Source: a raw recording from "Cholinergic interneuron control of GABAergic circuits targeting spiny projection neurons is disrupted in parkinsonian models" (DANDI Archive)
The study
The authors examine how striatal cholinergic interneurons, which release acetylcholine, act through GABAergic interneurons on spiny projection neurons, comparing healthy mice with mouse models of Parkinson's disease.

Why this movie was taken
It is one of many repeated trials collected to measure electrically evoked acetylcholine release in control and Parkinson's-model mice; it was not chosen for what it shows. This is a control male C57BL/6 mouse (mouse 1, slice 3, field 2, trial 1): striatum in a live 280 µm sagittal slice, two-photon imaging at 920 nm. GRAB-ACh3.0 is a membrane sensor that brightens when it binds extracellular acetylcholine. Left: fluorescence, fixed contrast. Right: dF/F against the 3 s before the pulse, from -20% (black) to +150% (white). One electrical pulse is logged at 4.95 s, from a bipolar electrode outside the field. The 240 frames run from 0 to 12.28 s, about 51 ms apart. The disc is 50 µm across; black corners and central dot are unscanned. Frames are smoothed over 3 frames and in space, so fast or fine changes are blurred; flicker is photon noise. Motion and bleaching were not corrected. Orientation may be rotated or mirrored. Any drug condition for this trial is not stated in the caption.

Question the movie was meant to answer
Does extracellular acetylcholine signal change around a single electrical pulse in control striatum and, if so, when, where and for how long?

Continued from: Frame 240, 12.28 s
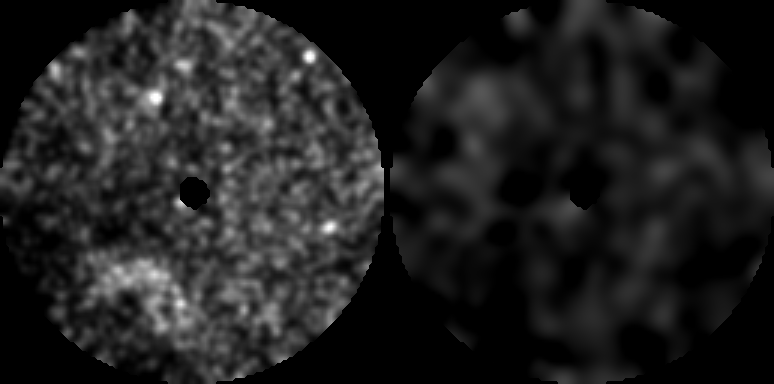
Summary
Striatal cholinergic axons release acetylcholine, which acts on muscarinic and nicotinic receptors until acetylcholinesterase and diffusion remove it. GRAB-ACh3.0 reports what reaches the sensor-bearing membranes. Until about 4.83 s, acetylcholine stayed near rest, with only brief, unrelated flicker and a slow dimming that is probably bleaching; steady tone is hidden in the baseline. A small field-wide step at 4.88 s and a clear rise at 4.93 s belong to the response to the 4.95 s pulse, because each image blends three frames. The signal rose across most of the field, averaging about 51% above baseline at 4.98 s and 56% at 5.04 s, and was falling by 5.14 s. It was below half its peak at 5.24 s, about a fifth at 5.60 s, an eighth at 5.75 s and at rest by 7.30 s, with no second field-wide event through 12.28 s. Synchronous axonal release followed by rapid clearance fits this course. GABAergic interneurons and spiny projection neurons were not measured.

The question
Yes: extracellular acetylcholine signal rises once across the field, around the pulse. This trial answers "when" and "how long" fairly clearly, and "where" partly. The 4.93 to 5.04 s frames show the rise and peak, within about 0.1 s of the pulse; the signal then halves in about 0.2 s and is mostly gone 0.65 to 0.8 s after the pulse, with a faint tail. Frames before 4.88 s and from 7.30 s onward show rest. The response covers most of the neuropil, including that between the large patch and the centre, but is weak in the patch itself and in some of the dim tissue beside it. The centre leads the rim, but it does so in other strongly responding control trials too, so this is probably scan timing rather than spread. Blending prevents an exact latency, and release sites are not resolved. One trial without a stated drug condition cannot show reliability, nor whether cholinergic axons were excited directly.

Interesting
1. The large patch is the brightest broad structure, yet gains only about 10% while neuropil on both sides of it gains 55% or more. It arches around a darker area and may be autofluorescence, sensor trapped inside a cell, or membrane beside an unlabelled soma. Confidence is high that it responds weakly, low for the cause. Saturating acetylcholine, spectral imaging, a cell-body marker and a z-stack would separate these.

2. More than half of the signal was lost within 0.3 s of the pulse, followed by a slower tail, although published off times for this sensor in slices are 0.9 to 3.7 s [PMC9363114]. Free acetylcholine was probably briefer still. Confidence in the fast fall is high, since other control trials match it and the tissue did not shift. Partial acetylcholinesterase block should prolong the decay, as another inhibitor of the enzyme did for this sensor in striatal slices [PMC13449880]; a muscarinic antagonist that blocks the sensor should abolish the signal. Blocking M2/M4 receptors would also affect this muscarinic-based sensor, so testing autoreceptors needs another readout.

3. A spot a few micrometres wide between the patch and the centre stayed about 30 to 40% above baseline from 5.75 to 6.06 s, after its surroundings had faded. It could be a small local release or chance in dim tissue. Confidence is low. Recurrence at the same place in repeated trials, and its loss when action potentials or the sensor are blocked, would decide.

